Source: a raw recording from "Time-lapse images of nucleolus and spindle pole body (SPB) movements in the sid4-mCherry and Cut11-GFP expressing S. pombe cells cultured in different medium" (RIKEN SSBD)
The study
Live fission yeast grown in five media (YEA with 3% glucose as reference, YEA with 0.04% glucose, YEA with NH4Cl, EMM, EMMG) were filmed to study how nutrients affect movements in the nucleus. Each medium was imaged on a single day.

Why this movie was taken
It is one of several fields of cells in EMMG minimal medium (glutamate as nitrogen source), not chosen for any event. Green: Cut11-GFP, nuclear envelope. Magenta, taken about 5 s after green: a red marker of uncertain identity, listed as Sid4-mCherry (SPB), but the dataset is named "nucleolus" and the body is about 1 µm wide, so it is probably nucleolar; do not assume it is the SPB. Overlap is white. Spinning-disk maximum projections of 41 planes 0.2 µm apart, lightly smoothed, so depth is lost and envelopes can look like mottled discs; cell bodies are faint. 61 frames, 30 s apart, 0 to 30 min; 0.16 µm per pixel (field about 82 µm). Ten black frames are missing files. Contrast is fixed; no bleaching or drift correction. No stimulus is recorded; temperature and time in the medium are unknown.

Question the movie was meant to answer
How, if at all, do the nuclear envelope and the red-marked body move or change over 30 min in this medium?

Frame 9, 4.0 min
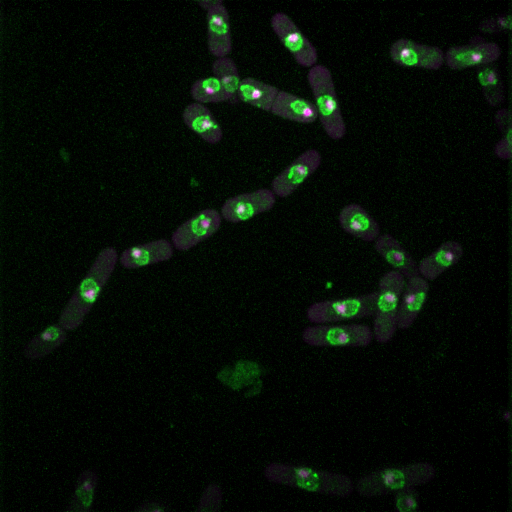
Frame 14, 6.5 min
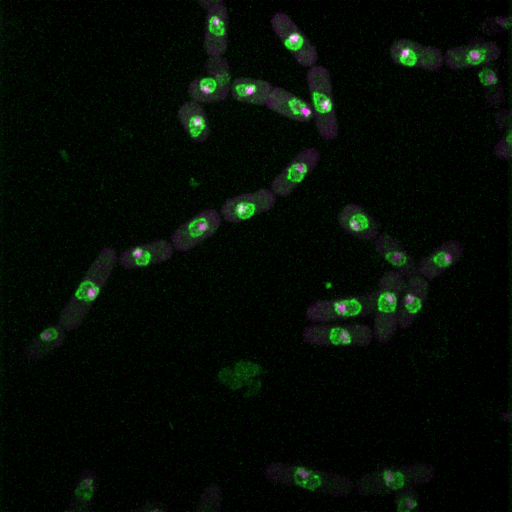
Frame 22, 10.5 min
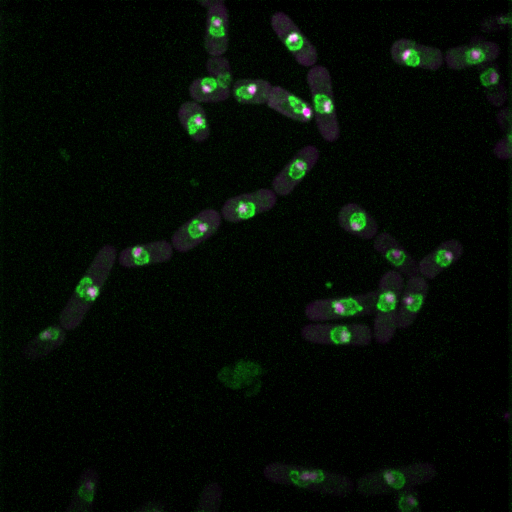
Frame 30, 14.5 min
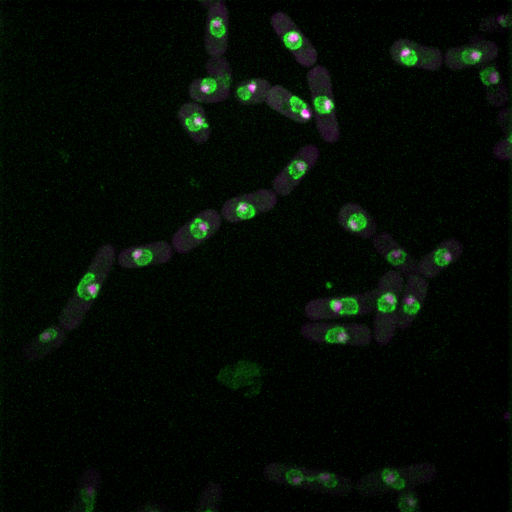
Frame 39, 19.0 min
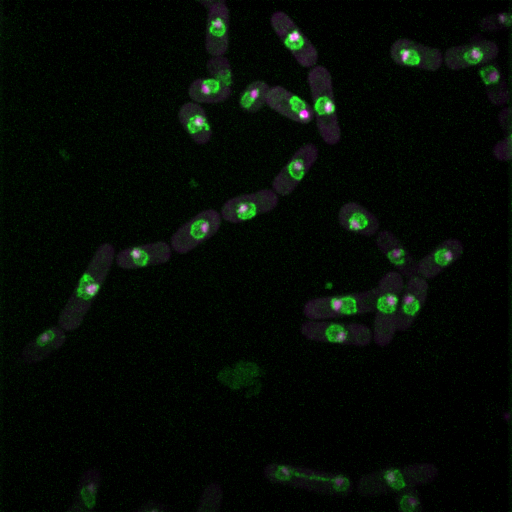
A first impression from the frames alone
A Cut11-rich envelope projection stays on one flank of an interphase nucleus for about 30 min. Seen: a finger or hook carrying Cut11 is visible from 0.5 min. It is inconspicuous just after the sisters snap apart and jolt this cell (6.5-7.5 min), then is seen on the same flank to 30 min. It emerges near the red body, whereas the brief points in other nuclei form opposite that body. Known: pushes from microtubules at the spindle pole body normally deform the envelope for seconds to minutes. Inference: its persistence, and a position away from where the pole is expected, favour a lasting membrane structure (excess envelope, a pore-cluster-stabilised tubule or a leftover of the last anaphase bridge) over a passing push. A stable tether to the cortex or a microtubule remains possible. The apparent loss after the jolt could be rotation out of the projection plane.

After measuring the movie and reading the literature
A nuclear-envelope finger that lasts half an hour
In one non-dividing fission yeast cell, a short finger rich in a nuclear-pore protein is seen on the same flank of the nucleus in 45 of 51 usable frames over 30 minutes, far longer than the roughly 90-second dents microtubules normally make; what holds it out was not tested.

What decides the cause could not be tested: there is no tubulin or membrane marker, no drug and no z-stack. What can be seen is how long one finger lasts.

Interphase fission yeast nuclei are dented continually by microtubules, but with Cut11-GFP these dents last about 90 s (PMC4490570). In one nucleus here, a narrow Cut11-rich finger leaves the flank next to the red body. Its tip exceeds the nuclear radius by at least 0.2 um in 45 of 51 usable frames, by 0.6-0.7 um on average early and late and at most 1.16 um. It is missing just after the neighbouring sisters separate and displace the cell (f14-18), short in f19-25, then present in every usable frame from f26 and longer towards the end.

The vector from red body to tip is 1.93 um at 21 degrees before the jolt and 2.05 um at 29 degrees after. That favours one structure briefly turned out of view, but the projection cannot prove it. The finger appears in single frames, moves with the nucleus, peaks at 1.6-1.8 times the mean rim signal and grows while the movie dims, so averaging, drift and bleaching did not make it. Superposition of a separate structure remains possible.

In five other movies, early, middle and late mean images show no matching finger. One rich-medium nucleus keeps a Cut11 knob in 49 of 49 usable frames, at the end opposite the red body, while a spike on its other end comes and goes within about two minutes. Lasting projections were thus seen in 2 of 146 tracked objects, in two media. The automatic measure was too unspecific to give a frequency. The first reader's contrast of sides does not generalise, and with the red marker's identity uncertain, "away from the pole" cannot be used.

The likeliest reading is a lasting outgrowth of surplus, pore-rich envelope, at about 42%. A long-lived microtubule or cortical hold follows at about 33%. The finger lies 33-40 degrees off the cell axis, close to the 30 degrees where microtubule fluctuations peak, and drug-induced envelope tubules need microtubules. Its tip is near the side wall, though a nucleus this wide makes that expected. A leftover bridge is unlikely: the finger points sideways, and the one bridge stub followed was gone within about 2.5 min of its last sighting. Stalled nucleophagy makes similar shapes, but in starved cells.

No source paper was found. Envelope tubules, projections and pore clusters are known under drugs, starvation or mutation. What is left as new is one example, with one related knob, in cells with no recorded treatment.

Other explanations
1. Held out by a long-lived microtubule bundle or attached to the side cortex: about 33% (raised after). For: angle near the microtubule maximum; tip close to the side wall; TSA-induced tubules in S. pombe vanish in MBC (PMC4490570). Against: about 30 min versus about 90 s. Wall proximity is weak: the nucleus nearly fills the cell width. Tip-anchoring test uninformative, because the red body, a nuclear reference, also had a slope near 0. Deciding test (MBC, labelled tubulin) cannot be run here.
2. Several short pushes at a favoured site: about 9%. For: loss at f14-18 and f22, short f19-25, angle. Against: present at 0.2 um or more in every usable frame of f26-61, constant tip geometry.
3. Stalled nucleophagy protrusion: about 6%. For: outward protrusions in S. pombe nucleophagy, extended ones in autophagy mutants (PMC13201548). Against: starved cells; puncta last several minutes; EMMG supplies glutamate; pore proteins use another route.
4. ER tubule or stray Cut11 aggregate projected beside the nucleus: about 6%. For: no z; a free-looking Cut11 dot exists in 3YEA_field12. Against: joined to the envelope in most frames and moves with the nucleus.
5. Leftover anaphase bridge: about 4%. Against: it points to the side wall, not along the axis; the one bridge stub followed, 3YEA_field12 (129,40), is visible to f34 and gone by f39. Time since division unknown.

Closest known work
Nearest: PMC4490570 (opened by passages): Cut11-GFP in G2 S. pombe; microtubule fluctuations last about 90 s, largest near 30/150 deg to the cell axis; slower decay in INM mutants; TSA gives abundant envelope tubules that disappear with MBC. Same marker and tubule-like shape. Differs: 5-min films; no 30-min finger in an untreated cell in the passages read. Left as new: one example lasting most of 30 min without a recorded drug or mutation.
PMC13201548 (opened): envelope protrusions in nitrogen-starved S. pombe; extended or dome-like projections in autophagy mutants after 24 h starvation, not seen in starved wild type. Differs in starvation, genotype, marker.
PMC8967992 (opened): pore clusters in nup132/nem1, rare rings in wild type, excess membrane shed by the anaphase bridge in nem1, about 20% fewer pores over the nucleolus. Differs: no lasting interphase finger in the passages read.
PMC6829894 (opened): review; stronger fluctuations near the SPB, lasting deformations in lem2 ima1.
PMC10659188 (opened): nucleophagy structures in yep1 mutants.
PMC6859503, PMC2222239 (search listing only; not opened): budding yeast nuclear shape.

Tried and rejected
Mis-aimed crop. First detector confused by overlaps, dim nuclei and red-body bulges, did not list the target among its top cases, crashed on the grey movie. Retuned versions find the target but give many false positives and miss the YEA knob; repeats therefore judged by eye.
Finger angle against red-body angle about the centroid: rho 0.19, not taken as independence because the red body lies near the centroid; the red-to-tip vector is nearly constant.
Tip-anchoring regression: uninformative.
My first by-eye angle of 40-50 deg off the axis was replaced by the measured 33-40 deg, which favours the microtubule rival more.

